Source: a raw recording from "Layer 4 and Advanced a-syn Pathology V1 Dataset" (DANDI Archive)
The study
Alpha-synuclein preformed fibrils, which seed Lewy-like aggregates, were injected into mouse primary visual cortex (V1), and neuronal calcium was imaged there in vivo: layer 4 at 3-6 months after injection, and another mouse line at 11-13 months.

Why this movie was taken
It is one of many runs in the collection, not chosen for its content. Live Scnn1a-Cre:GCaMP8s mouse 1155, 6 months after injection; the file does not say whether it received fibrils or was a control. Two-photon imaging of GCaMP8s, mainly in layer 4 excitatory neurons; it brightens when they fire and does not label aggregates. Left: fluorescence, fixed contrast. Right: same field, dF/F above each pixel's 30th percentile in the clip, black 0% to white +119%; decreases below baseline are not shown, fine speckle is noise and embossed edges are tissue motion. Spontaneous run, no stimulus stated. Raw frames 36-635 of 3000 at 10 Hz, 4 averaged per frame (0.4 s), 0-59.6 s on the clip's clock; brief events are blurred. Frames were rigidly aligned and smoothed; bleaching is uncorrected. Spatial scale is not recorded; the view may be rotated or mirrored.

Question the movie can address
Which cells, if any, change in fluorescence during this minute, when, and how are such changes distributed across the field?

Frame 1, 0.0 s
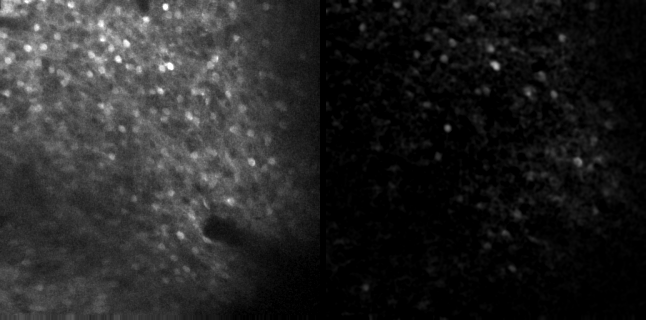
These are mostly layer 4 excitatory neurons of mouse visual cortex, the cells that receive thalamic input and pass it on to other layers. When one fires, calcium enters through voltage-gated channels, binds GCaMP8s and brightens the soma, then is buffered and pumped out, so the signal outlasts the spikes. With no stimulus stated, any activity here would come from ongoing thalamic and recurrent cortical drive, shaped by arousal. In other work, fibril-seeded alpha-synuclein aggregates can disturb synapses and firing, but this animal's treatment is unknown and aggregates are unlabelled, so the minute can show only how activity is shared among cells.

At the start the network is in a sparse state. Of the many labelled somata, perhaps a dozen or two stand above their own baseline, most only modestly; the strongest is one of the brighter cells in the densely labelled region, and others are scattered singly among quiet neighbours. Many equally bright somata show almost no dF/F, so their brightness probably reflects indicator level or resting calcium rather than current firing. A faint, diffuse rise among some cells could be neuropil activity. The dark, tapering gap is probably a blood vessel and its shadow, where neurons cannot be assessed.

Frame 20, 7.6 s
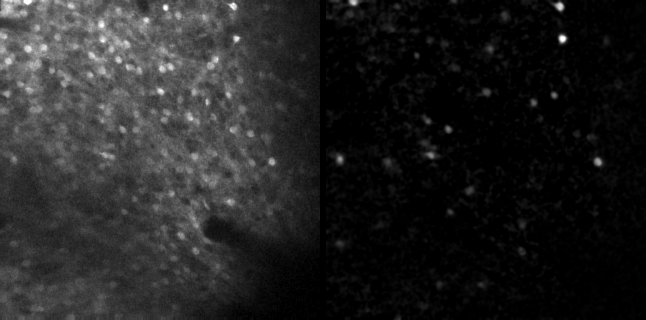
The network stays sparse, but the active cells turn over: individual layer 4 neurons take turns firing instead of the population rising together. The strongest neuron at the start fades by 2.4 s. Another flares by 1.2 s, and a third, only modestly active before, joins by 2.4 s; both fade between about 5 and 7.6 s. Because GCaMP8s decays within about a second after a few spikes, their seconds-long signals probably reflect repeated firing or bursts.

By 5.2 s a separate group is active: a soma at the field margin and an elongated profile, perhaps a soma with its proximal dendrite, rise within the same second or so, while a neuron at the opposite flank is already climbing at 4.0 s. By 7.6 s two other neurons dominate. The near-coincident rises could mean shared input, but one occurrence cannot exclude chance.

A weak, widespread rise at 1.2-2.4 s subsides afterwards. It may be brief neuropil drive, though slight tissue motion could also cause it.

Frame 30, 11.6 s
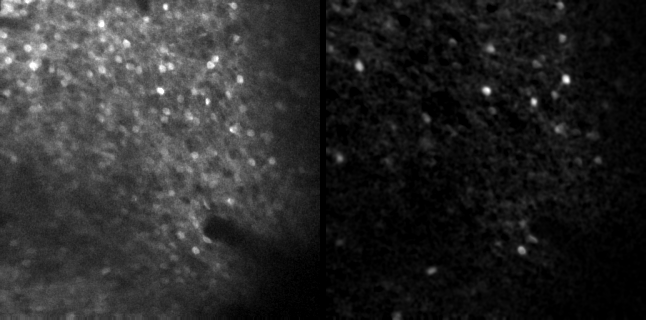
The layer 4 population hands activity to new cells, this time with several neurons overlapping and a faint rise in the tissue around them. The two neurons dominating at 7.6 s fade to modest levels by 8.8 s, as expected if firing slows and calcium is cleared. A neuron barely detectable at 8.8 s then climbs within about 1.5 s to be among the strongest at 10.4 s. A nearby cell, modestly active throughout, jumps alongside it and is declining by 11.6 s. A third strengthens only by 11.6 s, while one across the densely labelled region builds from 8.4 s onward. Such staggered timing suggests cells recruited individually, not one synchronous burst.

From 9.6 s a diffuse signal grows between somata and persists to 11.6 s, longer than the earlier weak rise. Quiet somata remain dark within it, which fits neuropil activity, probably dendrites and axons receiving shared input, perhaps helping recruit these cells. A slight focus or tissue shift could also contribute.

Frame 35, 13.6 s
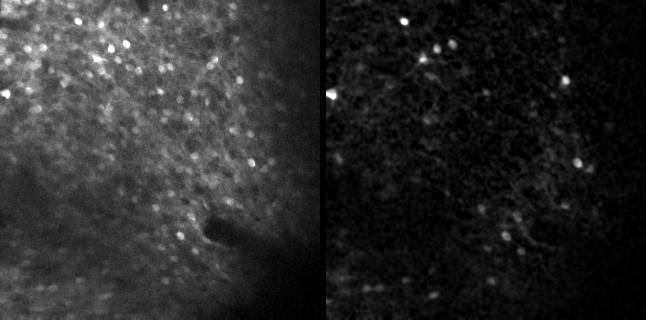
The layer 4 network passes through a short lull and then shows a largely new set of neurons, although the tissue also moves. The cells leading at 11.6 s decay together over about a second, and the diffuse signal between somata eases by 12.0-12.4 s, as expected if a shared drive weakened and calcium was cleared. One flank neuron dims but brightens again by 13.2 s, probably from renewed firing.

At 12.8 s two adjacent neurons in the densely labelled region rise within the same 0.4 s, with a third nearby. Their neighbour follows at 13.2 s and strengthens by 13.6 s, when a thin process, probably a dendrite, appears to extend from it. A neuron at the field margin and another on the opposite flank also surge by 13.6 s, as the diffuse signal returns.

The local cluster could reflect common thalamic input or recurrent excitation. However, the fine texture of the resting tissue changes lastingly between 12.4 and 13.6 s, so the focal plane has probably shifted and some recruits may simply have come into focus. Their staggered onsets fit separate firing better than one shift.

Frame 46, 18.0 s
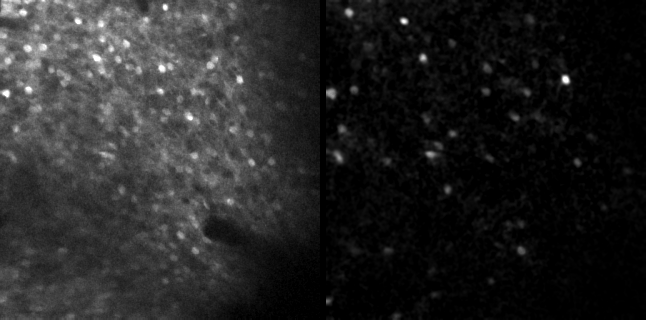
The layer 4 network now shows two kinds of activity: a few neurons stay active for seconds while others come and go around them. One flank neuron and one in the densely labelled region remain bright from 13.6 to 18.0 s, far longer than a single GCaMP8s transient, so they probably keep firing. The recent local cluster splits: two members fade by about 16.0 s, while the neuron with the apparent dendrite stays active although that process is no longer visible by 14.4 s. Shared onset therefore did not mean shared duration, perhaps because each cell's inputs or excitability differ.

A previously quiet neuron jumps by 14.4 s, then fades unevenly until 18.0 s, suggesting a burst followed by further, weaker firing. The field-margin neuron dims by 15.2 s and recovers by 16.0 s, consistent with renewed spiking.

A patch of diffuse signal peaks near 16.4 s and fades by 18.0 s. An elongated profile nearby rises with it, then a neighbour by 17.2 s, perhaps reflecting local neuropil input, though out-of-focus cells could contribute.

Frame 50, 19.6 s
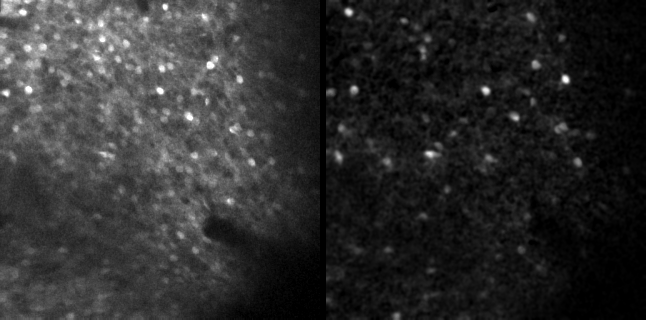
The layer 4 network recruits another handful of neurons, and then a faint, broad signal rises in the tissue around them. In the densely labelled region, one weakly active neuron climbs from 18.4 s, is strong by 18.8 s and stays so, suggesting continued firing. A second peaks at 18.8 s and then partly falls, more like a short burst. A third, already active, strengthens more gradually. Two earlier leaders fade as calcium is cleared, while the flank neuron stays bright. An elongated profile dims at 18.8 s but exceeds its 18.0 s level by 19.6 s, consistent with renewed firing.

The diffuse signal appears at 19.2 s and spreads across much of the field by 19.6 s, while the vessel region stays dark. It is probably neuropil receiving shared input, although a slight focus shift could contribute. Because the first recruits rose before it was detectable, a broad neuropil drive is less likely to have triggered them.

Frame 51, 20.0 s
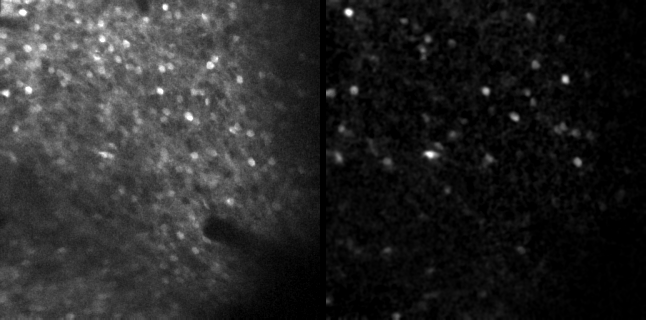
The faint, broad signal between somata loses about two-thirds of its height within 0.4 s, while a few layer 4 neurons keep their calcium high, so local firing outlasts whatever produced the diffuse rise. If that rise was neuropil, the shared input was brief. The fine texture of the resting tissue stays the same through the rise and fall, which favours a real, short-lived signal over a focal shift. In other recordings from mouse visual cortex, neuropil fluctuates coherently over at least 200 µm [PMC5519560], so a field-wide rise is plausible.

The elongated profile brightens further as its surroundings darken, which supports renewed firing in that cell rather than spillover from the background. The brightest neuron near the field corner also brightens slightly, so it is probably still spiking. Several others, including two strong cells in the densely labelled region and the long-active flank neuron, dim modestly, as does an adjacent pair near the flank. That fits slowing firing and calcium clearance, although loss of the diffuse signal could account for part of it. No strong new neuron joins.

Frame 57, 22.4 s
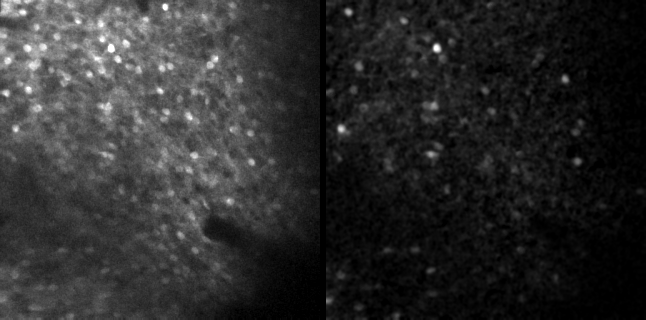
The layer 4 network drops to a quiet background carried by a few persistent neurons, then appears to hand over abruptly to new cells. The elongated profile and the neuron near the field corner stay bright to 22.0 s, probably through continued firing, and both dim by 22.4 s. Meanwhile one neuron in the densely labelled region appears by 21.2 s and another builds more gradually to 22.0 s; both then weaken, suggesting short, independent bursts.

At 22.4 s, a nearly silent neuron becomes the strongest in the field within 0.4 s, a modestly active cell at the margin surges, and a small group between them brightens. The diffuse signal, creeping back from 21.6 s, steps up around them. Shared neuropil drive could have recruited these cells, but this is also the sharpest change in the fine texture of the resting tissue so far: the new leader's profile widens and blurred neighbours become crisp. The focal plane has therefore probably moved, and some of these neurons may only have come into view. How much of the handover is firing cannot be told here.

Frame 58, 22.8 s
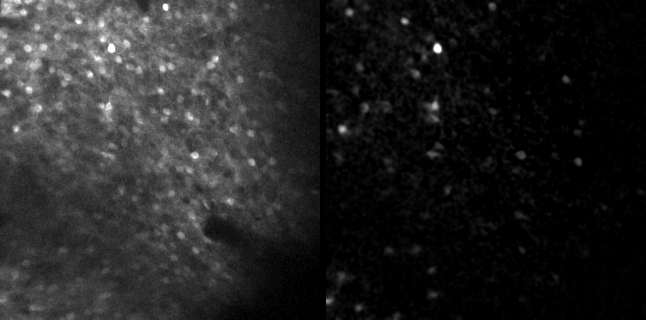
The layer 4 network keeps most of its new bright cells while the diffuse signal around them collapses within 0.4 s. The resting tissue keeps the texture it took on at 22.4 s, so this loss is not the focal plane moving back; brief neuropil input ending fits better. The neuron that led at 22.4 s brightens further against this darker background, so its calcium is probably still rising. The margin neuron eases but remains strong.

In the small group between them, one soma holds its signal and a short process now stands out above it, perhaps a proximal dendrite, while its immediate neighbour fades. A profile just below sharpens, and a soma farther away, barely detectable before, rises with a darker centre, as expected when GCaMP8s is largely excluded from the nucleus. An elongated profile continues to dim, consistent with calcium clearance.

Neighbours thus diverge within one unchanged focal plane, which is better evidence for separate firing than their shared appearance was.

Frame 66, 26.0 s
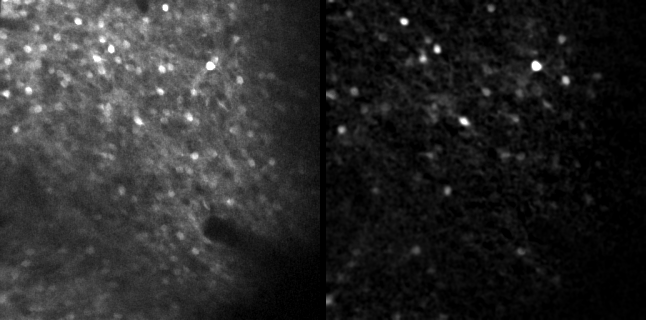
The layer 4 network passes activity through two overlapping sets of neurons, each still sparse. As the 22.4 s leader slowly declines, its close neighbour, faint at 23.2 s, is strong by 24.0 s, and a nearby cell in the densely labelled region intensifies and stays high to 26.0 s. A distant isolated neuron and a flank neuron climb more gradually, peaking near 24.4-24.8 s, then fade as calcium clearance overtakes entry. The small group active at 22.8 s dims meanwhile.

The second handover is abrupt: between 24.8 and 25.6 s, one barely active neuron becomes the strongest in the field and another surges from almost nothing. Both remain strong at 26.0 s, probably through bursts of spikes. Several cells around them brighten weakly, with a local haze, which could reflect shared thalamic or recurrent input. However, the embossed texture shows tissue motion, and the fine pattern of the resting tissue changes lastingly at 25.6 s. The haze and thin streaks are therefore weak evidence, and even the two somata may owe part of their rise to a shift in focal plane.

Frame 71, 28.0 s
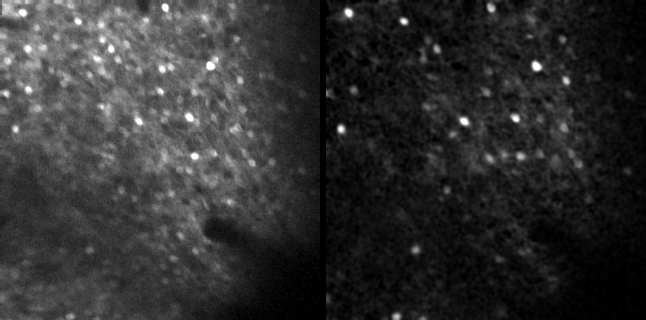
The layer 4 network holds a few neurons active while recruiting others at different speeds. The two cells that surged before 26.0 s stay strong throughout, probably through continued spiking. Between them and the vessel, one neuron rises from faint at 26.0 s to strong by 26.8 s, holds to 27.6 s, then weakens, like a burst of about a second followed by calcium clearance. Another, faint at first, builds steadily to rival the leaders by 27.6-28.0 s, suggesting accumulating spikes. A third peaks only briefly at 27.2 s. A distant corner neuron climbs late and is strong by 28.0 s, while an adjacent pair in the densely labelled region declines.

The tissue between somata brightens twice. A field-wide rise peaks at 26.4 s and mostly ends by 26.8 s with no change in resting texture, so brief neuropil input is the better reading. A second builds over 27.2-28.0 s to a similar height, with a string of weak somata around the burst neuron. Shared input could explain this too, but the resting texture drifts slowly meanwhile, so a focus change may contribute.

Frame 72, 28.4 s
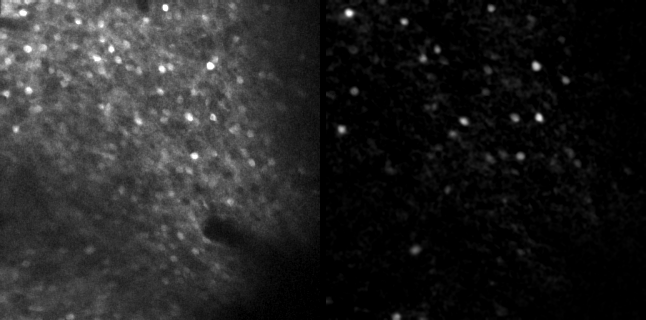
The layer 4 network ends this interval with one neuron firing while most of its recent activity weakens. A cell already beginning to rise at 28.0 s becomes one of the strongest within 0.4 s and also brightens in the raw fluorescence, its outline no wider than before, so a burst of spikes is likely. Its close neighbour, a leader moments ago, drops sharply, as do several other strong cells. A smaller rise appears in a soma farther into the densely labelled region, whereas one distant corner neuron stays bright and probably keeps spiking.

The string of weak somata near the vessel fades with the diffuse signal, one member almost disappearing. Calcium clearance after a brief shared input could explain part of this. But the fine texture of the resting tissue changes abruptly in the same 0.4 s, so the focal plane has probably moved, and the joint dimming of so many cells should not be read as a network shutdown. The one strong riser, moving against that drop, is the firmest evidence of cell-specific firing here.

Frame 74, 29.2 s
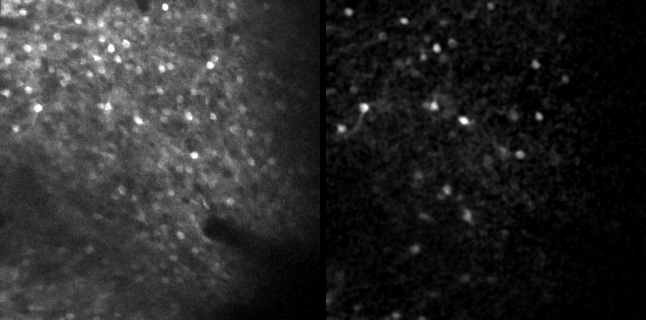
The layer 4 network barely changes to 28.8 s, then brightens within 0.4 s in several separated neurons. One near the field margin goes from almost undetectable to among the strongest, and a thin, curved process appears with it, also faintly visible in raw fluorescence. This is probably a dendrite; although it passes close to an already active neighbour, that is not evidence of a connection. A second, weakly active neuron jumps and takes on a tapered outline, perhaps a proximal dendrite, while a third intensifies from an already high level, consistent with renewed bursting.

Weaker rises appear near the vessel, and a faint diffuse signal spreads between somata. Meanwhile several earlier leaders dim as firing slows and calcium is cleared. Shared thalamic or recurrent input could recruit such scattered cells together. However, the resting tissue changes texture again at this moment, about as sharply as at 28.4 s, and a blurred profile becomes the crisp margin soma. The focal plane has probably shifted once more, so even the strong rises and the process may be partly cells entering focus.

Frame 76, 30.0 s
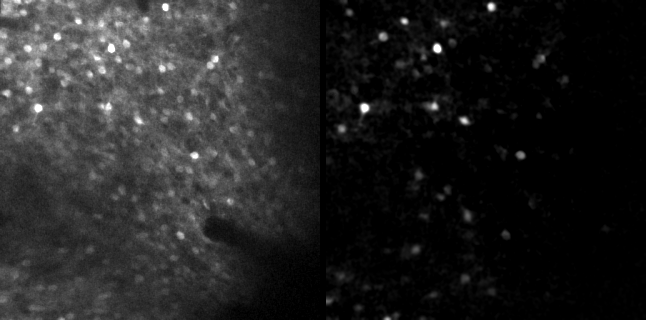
The layer 4 network sheds its diffuse signal again, while a few neurons keep building calcium. A cell in the densely labelled region, already active at 29.2 s, is among the strongest by 29.6 s and stays so. A neuron at the field's edge climbs steadily from faint to strong by 30.0 s and also brightens in the raw fluorescence, and a third rises more modestly. Growing while the tissue around them darkens, these cells are probably still firing.

The neuron with the curved process brightens at its soma, but the process fades to a short stub. Thin dendrites can clear calcium faster than somata because of their high surface-to-volume ratio, though a small focus shift could also remove the process from view.

On the sparsely labelled flank, two active cells fall away with the haze as one near them holds steady. That fits calcium clearance after brief shared input, but the raw texture changes again, so movement probably contributes.

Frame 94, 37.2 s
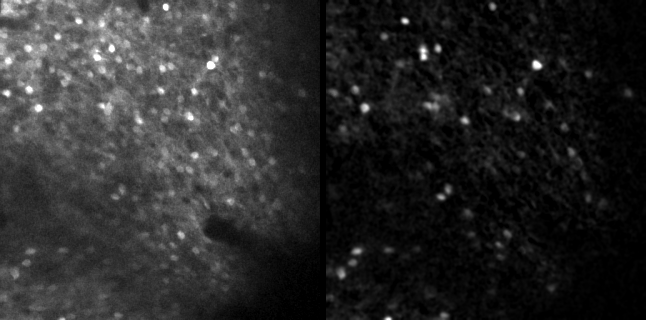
The layer 4 network replaces its leaders slowly this time. The neuron that had the curved process and its fellow leaders stay strong to about 33.6 s, then dim over several seconds. That is slower than one GCaMP8s transient, so their firing probably tapers off rather than stopping. An elongated neuron weakens by 34.8 s and recovers by 36.0 s, consistent with renewed spiking.

Replacements join separately. A small flank group appears by 32.4 s and persists, while a close pair in mid-field strengthens by 34.8 s. Beside a fading leader, two adjacent profiles build from faint at 33.6 s to strong by 37.2 s.

Another touching pair trades dominance: one cell leads at 31.2 s, its neighbour at 32.4 s, and both weaken by 36.0 s before that neighbour surges at 37.2 s, also in raw fluorescence. Contact therefore does not lock their firing together.

The embossed haze at 37.2 s suggests tissue motion, so the weak rises within it are uncertain.

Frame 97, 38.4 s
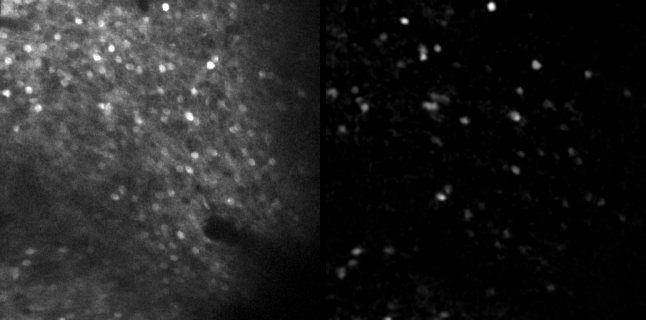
The layer 4 network lets one set of bursts decay while a few scattered neurons build calcium to replace them. The touching-pair cell that surged at 37.2 s is already weaker by 37.6 s and modest by 38.4 s, as is a strong neuron on the far side of the densely labelled region. This fits short bursts followed by calcium clearance.

Meanwhile a neuron at the field margin climbs from 37.6 s to become the strongest at 38.4 s. Another, modest at 37.2 s, is strong by 38.0 s, and a third emerges nearby from almost nothing. Their rises are staggered and oppose the falling background, so cell-specific firing is likely.

Close neighbours again diverge: in the mid-field pair one soma dims as the other stays active, and of two adjacent profiles one fades faster.

The embossed haze recedes as these somata remain, supporting motion as its main source. A small diffuse patch persists beside an active cluster, perhaps local neuropil or out-of-focus cells.

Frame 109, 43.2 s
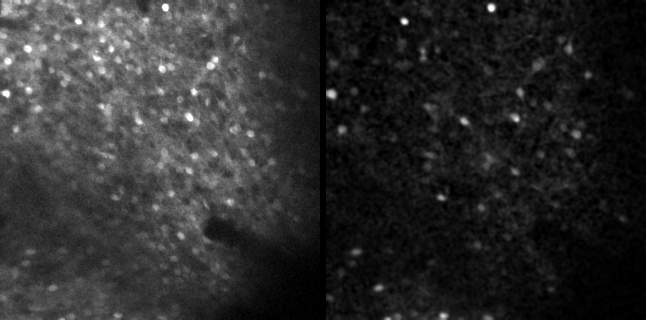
The layer 4 network keeps a small core of neurons firing while short bursts come and go around it, then a faint, broad signal returns. The margin neuron that led at 38.4 s and another nearby stay strong throughout, far longer than one GCaMP8s transient, so they probably keep spiking. A neuron at another margin joins them, strong from 40.8 s to the end.

Other cells fire more briefly. One flank neuron jumps from almost nothing by 39.2 s, weakens by 40.8 s and recovers by 43.2 s, consistent with two bursts. Near the vessel, of two cells detectable at 39.2 s, one builds to 40.8 s and then fades while the other flickers weakly. In the touching pair, dominance passes to the other cell by 40.0 s, again showing independent firing.

By 43.2 s several somata strengthen, one with a thin process, within a diffuse rise that spares the vessel. Shared neuropil input fits, but the raw texture shifts slightly too, so a focus change may contribute. The streaked haze at 40.8 s is probably motion.

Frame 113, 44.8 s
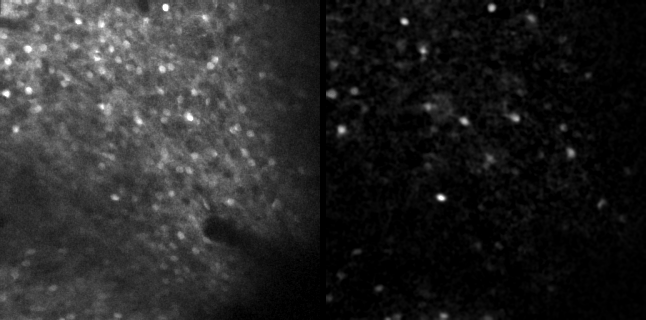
The layer 4 network narrows to fewer active neurons as the broad signal between somata falls by about half within 0.4 s of 43.2 s and then lingers to 44.4 s. One isolated neuron beyond the densely labelled region does the opposite: it brightens by 43.6 s, joins the leaders and is the strongest in the field by 44.8 s. Two mid-field somata and a cell in the densely labelled region also remain high, so all probably keep spiking through the loss of haze.

On the flank, one soma fades by 44.0 s as its close neighbour strengthens, and two cells nearer the top of that flank, including the one with the thin process, largely disappear. The margin neuron active since 40.8 s dims while a neuron near it rises, and one member of a close pair elsewhere outgrows its partner at 44.0 s. These opposed changes between neighbours favour separate firing over a shared shift in focus.

A diffuse patch beside one soma outlasts the haze, perhaps local neuropil or an out-of-focus cell. A profile near the vessel shows only at 44.0 s and may be motion.

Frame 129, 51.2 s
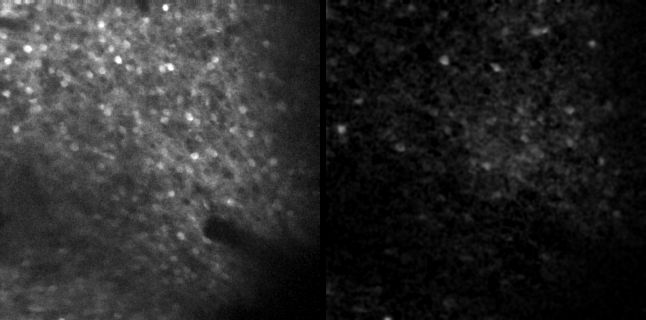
The layer 4 network runs down from a set of strongly firing neurons to a near-lull, then a diffuse signal appears with little somatic activity in it. The isolated leader declines from about 45.2 s and is faint by 49.2 s, slower than one GCaMP8s transient, so its firing probably tapers. An elongated profile, strong by 46.0 s, holds to 47.6 s. A soma with a short process stands out from 46.4 s where there had been only a diffuse patch, which may therefore have included its neurites, then weakens. By 49.2 s most leaders are weak, but the margin neuron is still clearly active and leads the field.

The decline is not purely neuronal: the resting texture drifts steadily and lastingly between about 47.6 and 50 s, so cells fading together may partly be leaving focus.

Two somata in the densely labelled region are up by 50.0 s and persist, also in raw fluorescence, so they are probably firing. A mid-field haze comes at 49.2-49.6 s, ebbs by 50.8 s and jumps at 51.2 s without comparably strong somata. Subthreshold neuropil input could do this, but the texture also shifts at 51.2 s.

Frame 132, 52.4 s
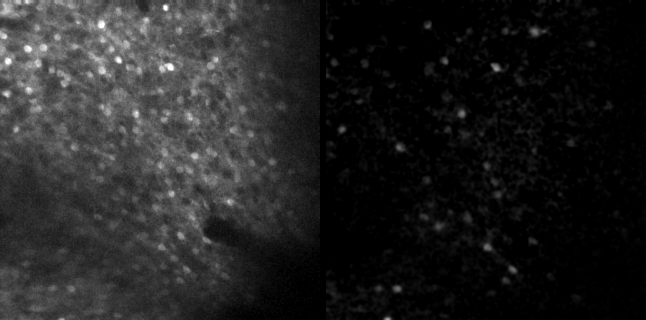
The layer 4 network loses its diffuse signal while most somata within it stay quiet and a scattered set of other neurons becomes active. The mid-field haze thins over about a second and is nearly gone by 52.4 s, more gradually than the earlier collapses, which fits either waning neuropil input or a focus change.

Against this fall, one mid-field neuron appears at 52.0 s and strengthens by 52.4 s, another near the field margin rises only at 52.4 s, and both brighten in raw fluorescence, so firing is likely. A neuron that had dimmed through 52.0 s rebounds, suggesting a second burst, while a cell peaking at 51.6 s decays.

Beyond the vessel, several somata emerge together at 52.0 s, two of them apparently joined by a thin process, perhaps a dendrite. Shared input could recruit them, but the resting texture steps at exactly this moment, many somata there also sharpen in the raw view, and a vessel-edge profile appears only at 52.0 s. A shift in focal plane is therefore the more economical explanation for their joint appearance.

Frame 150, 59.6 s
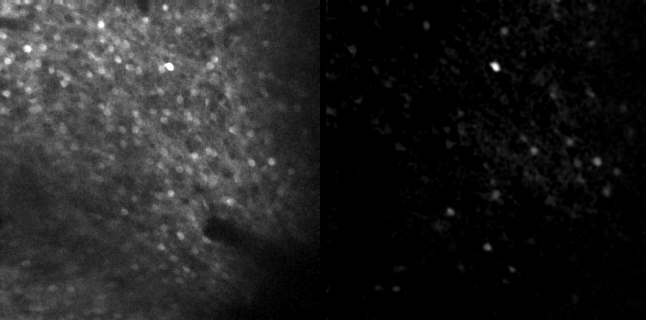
The layer 4 network ends the minute dominated by one neuron while small groups turn over around it. That cell, active at 52.4 s, leads by 54.4 s and stays high, with ups and downs, to 59.6 s, also in raw fluorescence. Sustained spiking is likely, though averaged frames cannot resolve its bursts. A second neuron, isolated in the sparsely labelled tissue away from the vessel, is strong from 53.2 s, peaks at 54.0 s and fades after about 57 s.

Beyond the vessel, the two somata that seemed joined by a process separate in time: one is strong at 53.6-54.8 s, then fades, while the other dims by 56.0 s and rebounds at 57.2 s. This supports independent firing over the focus shift suggested earlier, and the process does not persist.

On the sparsely labelled flank, one neuron peaks at 58.4 s and its neighbour at 58.8 s, still raised at 59.6 s, while a cell nearby stays weakly active from 56.0 s. The haze at 53.6 s is gone by 54.8 s and returns weakly at 57.2 and 59.6 s. Far fewer cells are raised than in mid-minute, and none of this can be linked to alpha-synuclein here.

